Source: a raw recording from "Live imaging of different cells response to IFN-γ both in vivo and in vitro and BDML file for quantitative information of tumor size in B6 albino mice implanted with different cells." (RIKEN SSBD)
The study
Mouse tumour cell lines carry a two-promoter interferon sensing probe and are imaged in culture and, as subcutaneous tumours, in mice. The collection also includes tumour-size data.

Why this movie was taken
It is one of several fields from the untreated arm of a proliferation assay. MC-38 colon adenocarcinoma cells stably carrying ISP-GAS grow in a glass-bottom 96-well plate without added IFN-γ; these culture movies include no treated counterpart. Left: DIC. Right, same field: cyan is nuclear Turquoise-GL from the constitutive PGK promoter (reference); red is mCherry-Akaluc driven by GAS repeats; overlap looks whitish. Widefield, 40x, one plane, 0.64 µm per pixel, field 327 µm wide. Eleven frames, nominally 2 h apart, at 0.0, 2.6, 4.6, 6.5, 8.6, 10.6, 12.6, 14.6, 16.6, 18.6 and 20.6 h; time since plating is unknown. Single cells cannot always be followed between frames. DIC shading was removed and red lightly smoothed; there is no registration, fluorescence background or bleaching correction. Red has few counts and is stretched far more than cyan, so visible red alone does not show interferon stimulation, and brightness cannot be compared between movies.

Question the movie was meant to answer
Without added IFN-γ, what happens over about 20 h to the number, arrangement and appearance of the cells, and to the reference and GAS reporter signals?

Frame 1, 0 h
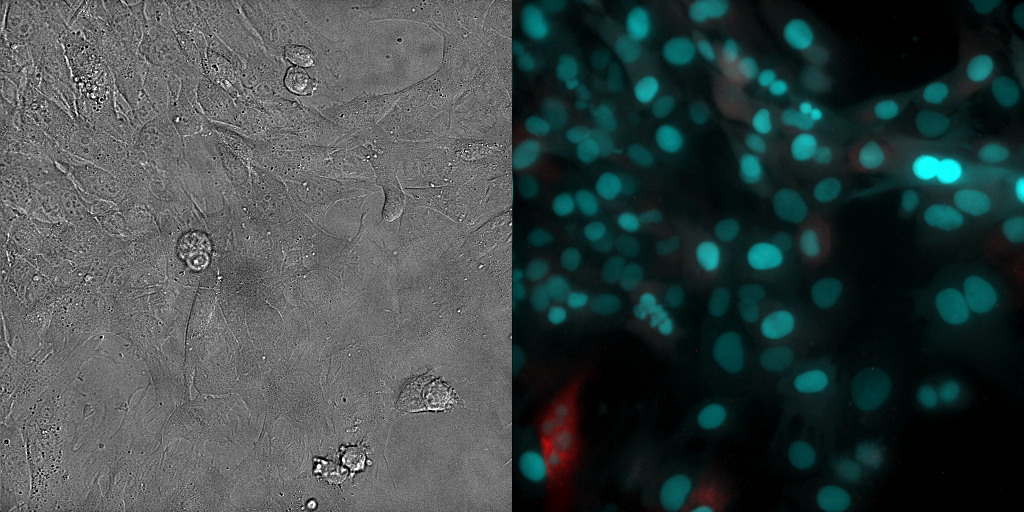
These MC-38 colon carcinoma cells carry two readouts. The PGK promoter drives nuclear Turquoise-GL whether or not interferon is present, while GAS repeats drive mCherry-Akaluc. Normally, IFN-γ binding to its receptor activates JAK1/2, and phosphorylated STAT1 dimers enter the nucleus and bind GAS sites. With no IFN-γ added, the movie probes growth and the reporter's resting behaviour.

The culture is already crowded but uneven. Spread cells pack and partly overlap in the upper left, where Turquoise nuclei are small and superimposed; toward the lower right, larger nuclei sit farther apart in very flat cells. A few cells are rounded and granular; the ragged, blebbed ones are probably dying, though a single frame cannot exclude division for the smoother ones. Turquoise varies widely between nuclei, plausibly through differences in transgene copy number, integration site or cell thickness.

Some nuclei are abnormal. One is a cluster of lobes in a cell that still looks flat in DIC, which favours faulty chromosome segregation over apoptosis. Another cell holds several small, weakly Turquoise-positive nuclear bodies in mCherry-rich cytoplasm. Most cells show little mCherry, so this outlier probably reflects leaky basal expression or unusual integration, although endogenous STAT1 activity or autofluorescence remains possible.

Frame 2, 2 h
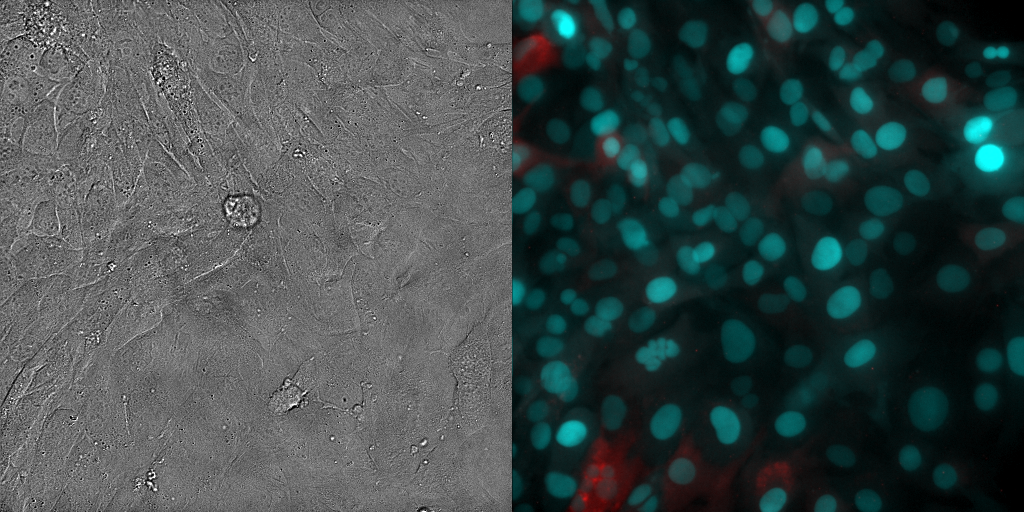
The layer has shifted and rearranged over these 2.6 h. Many nuclei, especially on the sparser side, moved the same way by roughly 40 µm, so a field shift probably accounts for much of the change and carried the gap near the upper edge toward the corner, with nuclei crowding in behind it. Visible Turquoise nuclei rose by about 30%, too many for division alone in this time, so entry into view must contribute. Others moved differently, so cells also migrated.

One rounded cell was probably not dying. At 0 h, two compact, touching nuclei lay in a rounded, granular body; now what is probably the same pair lies about 22 µm apart in a flat, granular cell. Respreading after a recent division would explain this, as would a binucleate cell that flattened out; no dividing stage was caught. Two small, compact paired nuclei at the upper right edge could be new daughters or dying fragments.

What is probably the same lobed nucleus persists as a rounder cluster in a flat cell. Apoptotic fragments usually come with shrinkage and blebbing, so this strengthens the case for faulty segregation.

The mCherry-rich cell with several nuclear bodies also appears to persist. Strong mCherry now appears in a few other cells near the field margins. Most cells remain dim, which argues against culture-wide GAS activation; entry of already positive cells is likelier than rapid induction.

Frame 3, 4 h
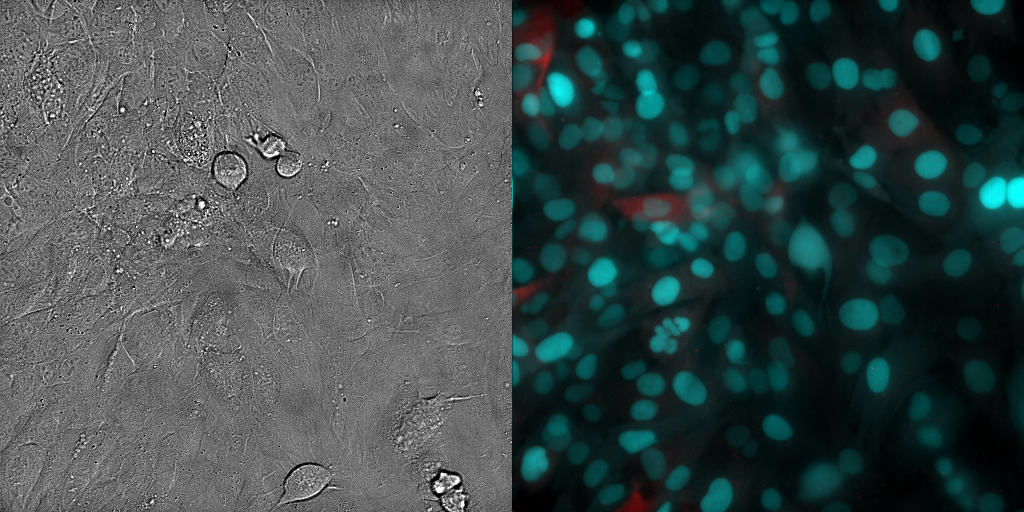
Several cells are rounding up, and in at least two the Turquoise has left its nuclear confinement. Right of centre, a smooth teardrop-shaped cell still tethered by thin processes shows Turquoise throughout its body and tail; a lens-shaped cell at the lower edge looks similar. This fits mitotic entry: actomyosin contraction and loss of adhesions round the cell, while nuclear envelope breakdown releases the soluble reporter. Neither shows a chromosome plate, so membrane failure in a dying cell remains possible. The best mitotic candidate is a smooth, round cell above centre, about 20 µm across. DIC shows a faint band across its middle, perhaps chromosomes aligned at metaphase, and Turquoise there is hazy, although overlapping nuclei obscure it. Ragged, blebbed bodies nearby are probably dying.

Individual cells moved in different directions. The very bright nuclear pair moved downward as the lobed nucleus moved upward, so migration is real, whatever shift the field made. That lobed nucleus has opened into a looser cluster, while its cell remains flat, still favouring faulty segregation.

mCherry remains patchy. A bright wedge now lies left of centre, perhaps a migrated or contracted cell concentrating existing reporter; nothing indicates a culture-wide interferon response.

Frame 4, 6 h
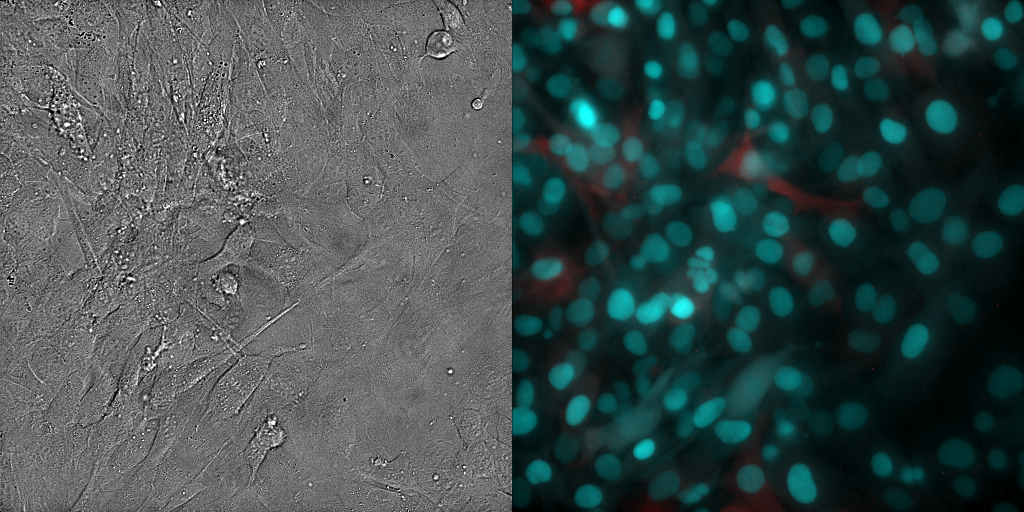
The monolayer keeps remodelling, with cells stretching and sliding past one another, but this interval weakens my mitosis reading. Two elongated cells in the lower centre now show Turquoise through most of the cell body, although DIC shows spread, spindle-like shapes there rather than rounding. Turquoise outside the nucleus therefore does not by itself mark mitotic entry; nuclear rupture, failed import or recent mitotic exit could also produce it. In other cancer lines, nuclear membranes rupture spontaneously and spill nuclear-targeted fluorescent protein, usually resealing within 30 min (PMC7529418). The teardrop cell is no longer recognisable, so whether it divided, respread or died is unknown.

The rounded group above centre has gone, without identifiable daughters, while a new rounded cell near the upper right edge carries diffuse Turquoise. The lobed nucleus has moved upward again with its lobes still distinct, and no shrunken, blebbing cell surrounds it, which favours a surviving multilobed cell.

An mCherry-rich angular cell with a long process lies above centre. It may be the earlier wedge, but that would require a move of about 65 µm, farther than most neighbours, so a different positive cell is as likely. Most cells stay dim, so reporter expression remains heterogeneous rather than broadly induced.

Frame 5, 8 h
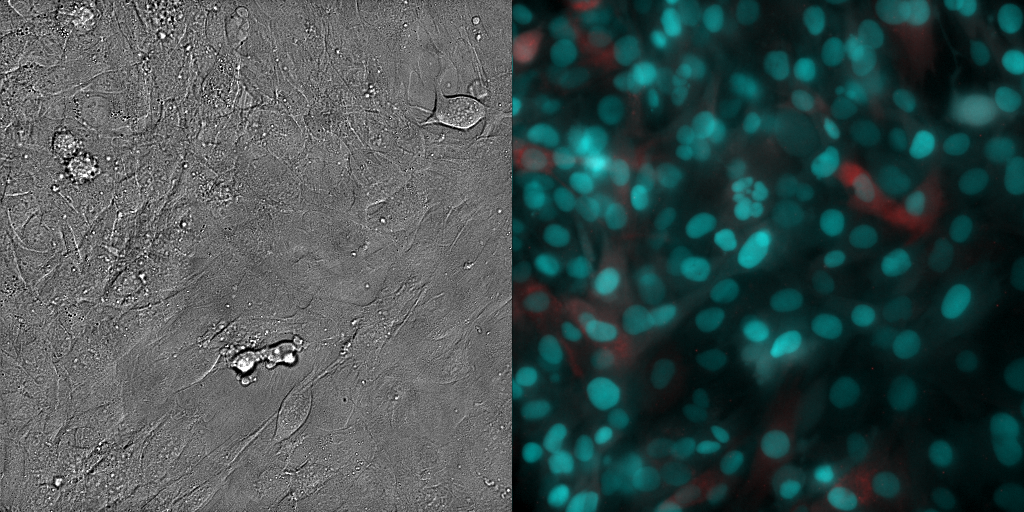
The cells keep exchanging places, and some are probably dying above a surviving layer. In the lower centre, a collapsed, heavily blebbed pair of bodies coincides with a hazy patch of Turquoise outside any nucleus. Blebbing with dispersed reporter suggests a dying cell whose nuclear envelope has failed. One of the two diffuse spindle cells lay nearby at 6 h, so it may be the source, but I cannot link them; neither is now identifiable.

The rounded cell near the upper right edge has probably become the smooth, tethered, lens-shaped cell there. Its Turquoise still fills the body. Normal mitosis usually lasts about an hour, so persistence for two hours would suggest mitotic delay or a non-mitotic cause.

The lobed nucleus has moved again with its lobes intact, supporting survival. A thick mCherry-rich streak now lies near where the angular cell's long process ended. It spans two Turquoise nuclei, so it may be a binucleate cell or two positive cells side by side, and I cannot say that the angular cell became it. Most neighbours remain dim, consistent with uneven basal expression.

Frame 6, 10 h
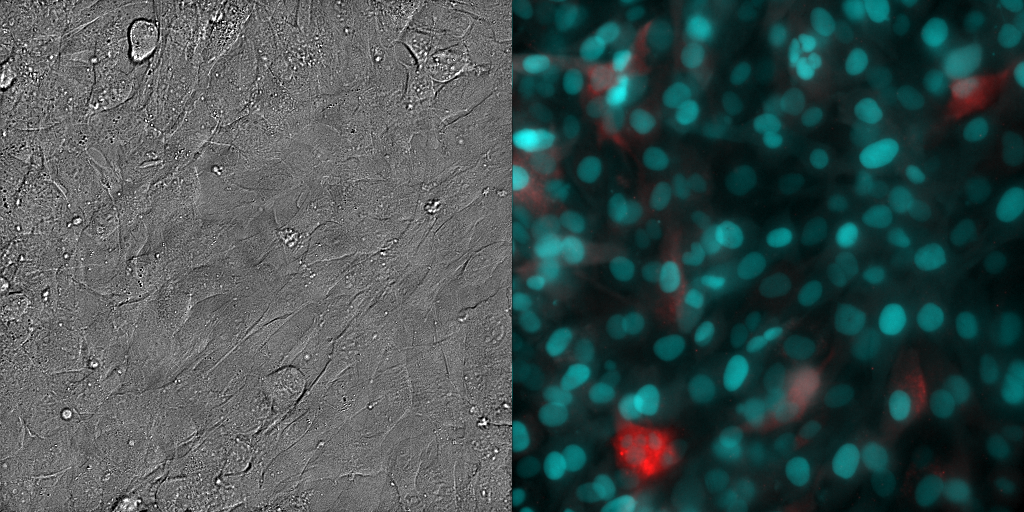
The MC-38 layer is reorganising faster than it is visibly growing. The lobed nucleus has moved almost 100 µm toward the upper edge. Much of this is probably a field shift: a distinctive pair of slender nuclei moved about 75 µm the same general way, and another untreated field shifted upward by about 50 µm over the same interval. The remainder would be crawling, if this is the same cell, and other nuclei did not all move together. The lobes remain distinct, again supporting a living cell. A compact mCherry-rich cell near the upper right edge has one obvious nucleus, so it is not securely the two-nucleus streak seen before.

The blebbed pair and its Turquoise haze are gone, and only a small granular remnant lies near where they would now be expected, as if most of the dead material had detached or drifted off. The smooth, lens-shaped cell is no longer seen; the same shift could have carried it out of view, so its outcome is unresolved.

A very bright mCherry cell now lies near the lower edge, enclosing several pale nuclear bodies, perhaps the multinucleate type noted at the start. It probably came into view from below. A thickened oval cell in the lower centre shows mCherry and Turquoise throughout, plausibly from contraction or lost nuclear confinement. Most neighbours stay dim, so mCherry expression remains sporadic.

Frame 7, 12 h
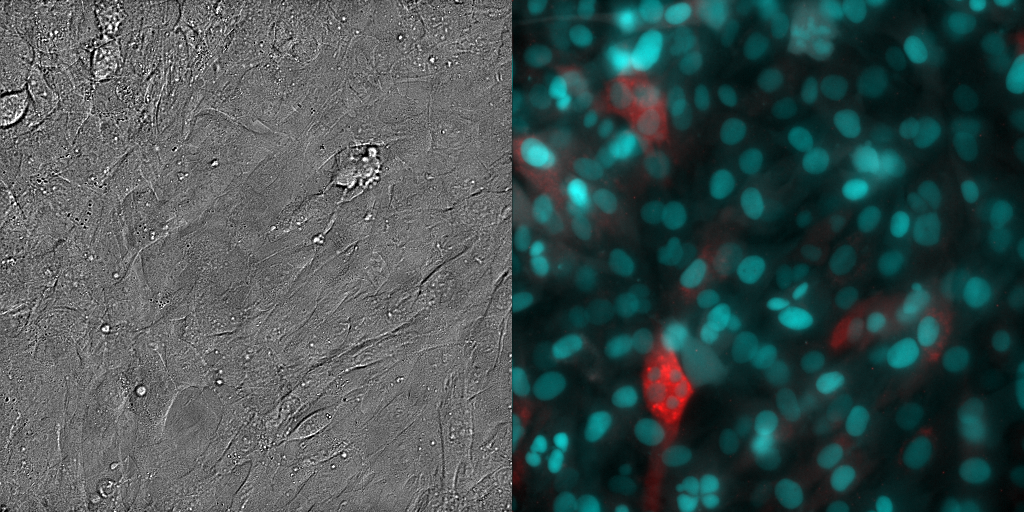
Multinucleation now looks like a recurring feature of this culture. A four-lobed nucleus lies at the lower edge, and four compact Turquoise-bright nuclei sit together at lower left in cells that are flat in DIC. Multipolar division or failed cytokinesis could produce these groups, although the quartet might instead be daughters of recent normal divisions. Near the upper edge is a third, paler cluster of lobes. With several such cells around, my tracking of one lobed nucleus, especially its 100 µm move, is less secure.

The mCherry-rich cell is probably alive: it keeps about five nuclear bodies, one roughly 12 µm across and the rest nearer 8 µm, while stretching from a rounded shape into a diamond with a long trailing process. It lies about 40 µm farther into the field, but many nuclei appear to have moved about 30 µm upward with it, and two other untreated fields shifted by 20–30 µm the same way. Most of that displacement is therefore probably a field shift, and the shape change is the better evidence of motility.

Right of centre, a newly blebbed, granular body coincides with hazy Turquoise, so another cell is probably dying. Most neighbours remain mCherry-dim, giving no sign of culture-wide GAS activation.

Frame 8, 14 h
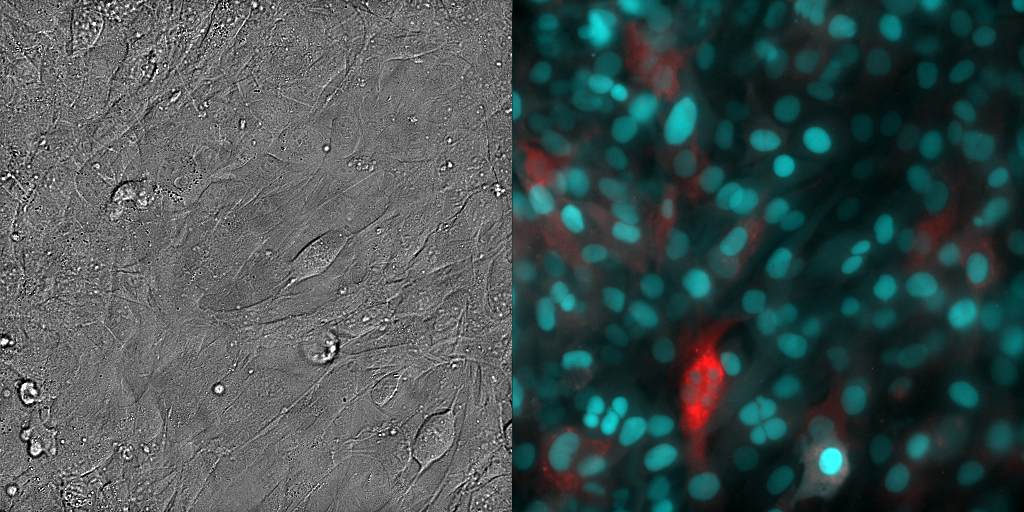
The multilobed cells are surviving as stable cells. The four-lobed nucleus from the lower edge and the tight quartet at lower left both persist with smooth, separate bodies. The quartet has stayed together for two hours, making fresh daughters of normal divisions less likely and a multinucleate cell more likely.

The quartet, the four-lobed nucleus and a slender nuclear pair moved in a similar direction by roughly 45–65 µm. Either a field shift or collective flow of the layer could do this; another untreated field stayed put over the same interval, so a stage-wide shift is not established. The mCherry-rich cell moved only about 25 µm, implying that it crawled relative to its neighbours; it kept its nuclear bodies while narrowing and extending a process.

Near the lower edge, a flat cell has an intensely Turquoise-bright, compact nucleus and both reporters in its cytoplasm. High expression overwhelming nuclear retention, or early nuclear condensation, could explain this; it may have entered from below. The earlier blebbed body is gone, but others now lie at left, so cell loss probably continues. mCherry remains patchy.

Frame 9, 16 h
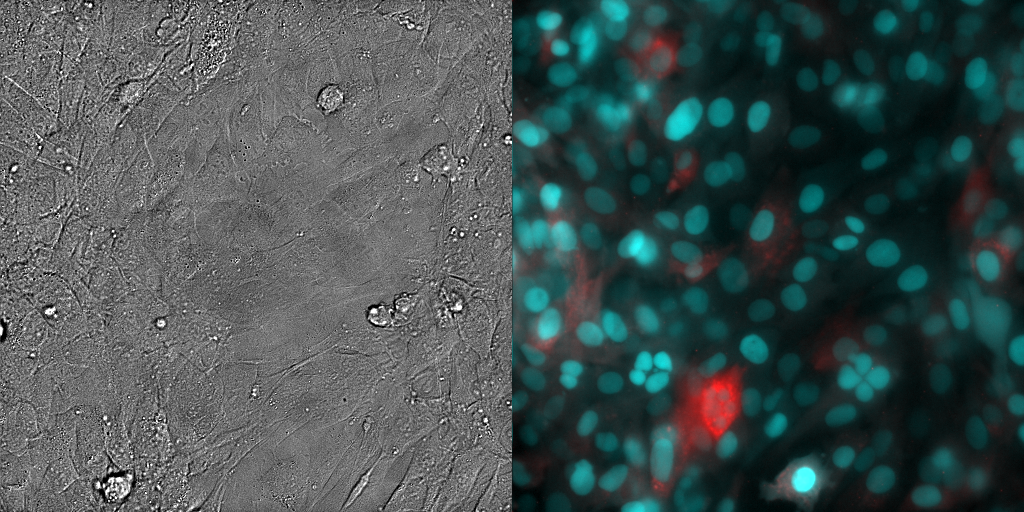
The MC-38 cells are crawling independently over this interval, because landmarks part company. A large Turquoise-bright nucleus in the upper layer hardly moves, while the quartet advances about 40 µm and what is probably the four-lobed cell about 70 µm. The compact-nucleus and mCherry-rich cells drift slightly the other way, so one shared field shift cannot explain this.

The quartet has drawn into a tighter ring around tiny Turquoise-positive bodies, probably micronuclei, strengthening the case for faulty segregation in a living multinucleate cell. The mCherry-rich cell keeps its nuclear bodies but has lost its long process and become broader and more angular, with dimmer mCherry beside it, either its own thin lamella or an overlapping neighbour.

The compact nucleus stays smooth and unfragmented after two hours, making rapid apoptosis less likely. New blebbed bodies right of centre and at lower left suggest continuing death. Neither clear divisions nor widespread mCherry induction is visible.

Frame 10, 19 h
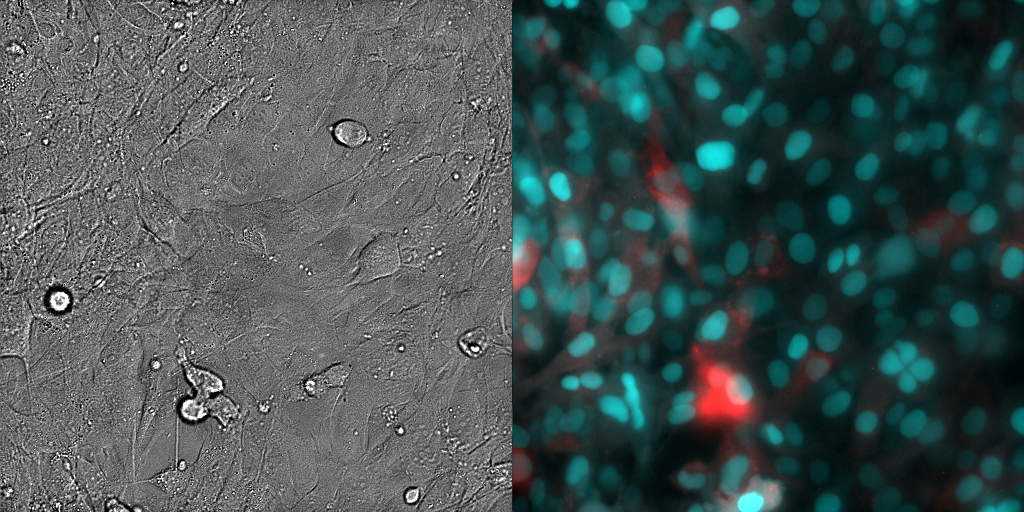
The mCherry-rich multinucleate cell is contracting and lifting off its neighbours, and may be dying. At 16 h it lay flat in DIC. Now a cluster of refractile, irregular lobes with a thin tether occupies its place, its mCherry has merged into an intense blurred mass, and its nuclear bodies can no longer be resolved. Contraction would thicken the cell and concentrate reporter it already holds, so the brightening need not mean GAS induction. Abnormal mitotic rounding is possible, but the ragged outline makes it less likely.

The quartet's nuclei have probably been drawn into an elongated chain beside a separate oval nucleus, with weak Turquoise in the tapering cell around them. Stretching of a migrating cell could squeeze the nuclei this way. The four-lobed nucleus keeps its petals after moving about 30 µm. The compact nucleus, if correctly followed, is smooth and more oval, further weakening apoptosis. mCherry elsewhere remains patchy, and I see no clear division.

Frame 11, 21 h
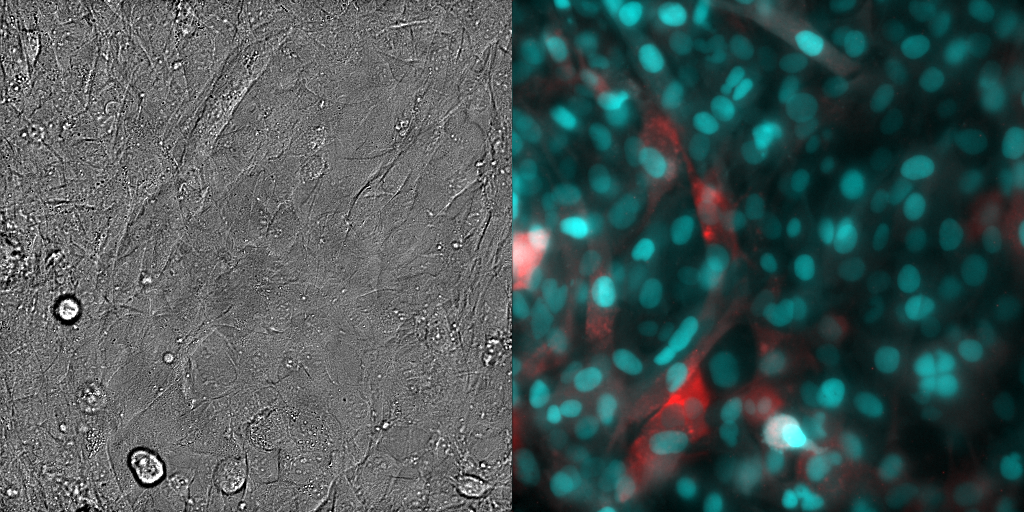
The contracted mCherry-rich cell is not simply dead, if my best candidate is right, but its outcome is uncertain. The refractile lobes are gone from its place, and a broad, flat mCherry-rich cell lies nearby with a long process. Its mCherry is less concentrated, as expected when the same reporter spreads through thinner cytoplasm. However, it holds two pale nuclei about 12 and 15 µm across, whereas the multinucleate cell had about five, mostly near 8 µm. Respreading would therefore need an abnormal mitosis that regrouped the nuclear material; an mCherry-positive neighbour with two small pale nuclei could be the other product. Equally, either cell may simply have moved in.

The compact-nucleus cell has probably rounded around its smooth, off-centre nucleus, with both reporters in its body and tail; death or retraction is possible. The quartet now probably forms a two-part rod, its nuclei perhaps overlapping, while the four-lobed nucleus survives with tighter petals.

Over 20 h this crowded layer remodelled continually, with probable cell loss and no division I could confirm. Visible nuclei rose from about 105 to 170 and levelled off after 12 h, but entry makes net growth uncertain. Turquoise stayed widespread. mCherry became more common, from about 3% of nuclei with clearly positive surroundings at 0 h to about 20% now, yet most cells stayed dim, so this is not culture-wide GAS activation.

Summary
MC-38 cells make nuclear Turquoise constitutively, while GAS-driven mCherry would normally rise after IFN-γ activates STAT1. Without added IFN-γ, this movie tests growth and resting reporter behaviour. At 0 h the layer was crowded on one side and sparse elsewhere. Visible nuclei rose from about 105 to 165 by 10 h and then levelled off near 170, spread throughout the field. Cells migrated and changed shape throughout, although shared displacements of tens of micrometres, probably field shifts, contributed around 2, 10 and 12 h. Rounded or blebbed bodies came and went, suggesting that some cells died and detached. I confirmed no division, but a paired nucleus that respread by 2 h and a banded round cell at 4 h are candidates. Multilobed nuclei recurred in flat cells; the quartet and four-lobed nucleus seen from 12 h probably persisted to 21 h. A few cells held strong mCherry amid dim neighbours. The brightest, multinucleate one contracted at 19 h. Its respreading by 21 h is insecure, because the best candidate has two larger pale nuclei rather than about five small ones.

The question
The movie answers this partly. Visible nuclei rose by about 60%, mostly before 10 h. This is compatible with proliferation, but migration, field shifts, overlap and changing focus prevent a growth rate or any separation of division from entry. Two other untreated fields differed widely, one nearly flat and one rising more than twofold. The layer became more evenly covered, while shapes kept changing and probable death continued (0, 8, 12 and 16 h). Turquoise stayed widespread but unequal between nuclei. mCherry stayed uneven, but nuclei with clearly positive surroundings rose from about 3% at 0 h to 20% at 21 h. The other untreated fields showed little consistent change or a fall, so entry, crowding, contraction or modest local activation could explain this. Nothing shows culture-wide GAS induction, but low counts, display stretching and no treated counterpart prevent a firm test of inducibility.

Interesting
1. Multilobed nuclei persist in flat cells, notably the quartet and four-lobed nucleus from 12 to 21 h. Faulty segregation or failed cytokinesis is plausible. I am fairly confident that these are living cells, less so of the cause. A histone marker, membrane label and minutes-scale imaging would separate division failure from nuclear deformation.

2. mCherry is concentrated in rare cells, including a multinucleate one (10–16 h). Unusual integration, leakiness or self-derived interferon signalling could explain it. Micronuclei have been proposed to activate cGAS–STING, but single-cell imaging found them to be poor triggers (PMC10837050), and the mCherry-dim quartet also argues against a simple link. Confidence in the cause is low. Phospho-STAT1 staining, JAK inhibition and subcloning would test it.

3. Turquoise fills some spread, spindle-shaped cells (6 h), not only rounded ones. Nuclear rupture, which spills nuclear-targeted reporters in other cancer lines (PMC7529418), impaired import or recent mitotic exit could produce this. I am moderately confident that the signal is extranuclear, but unsure why. Confocal imaging with lamin, DNA and a second nuclear-import reporter would help.

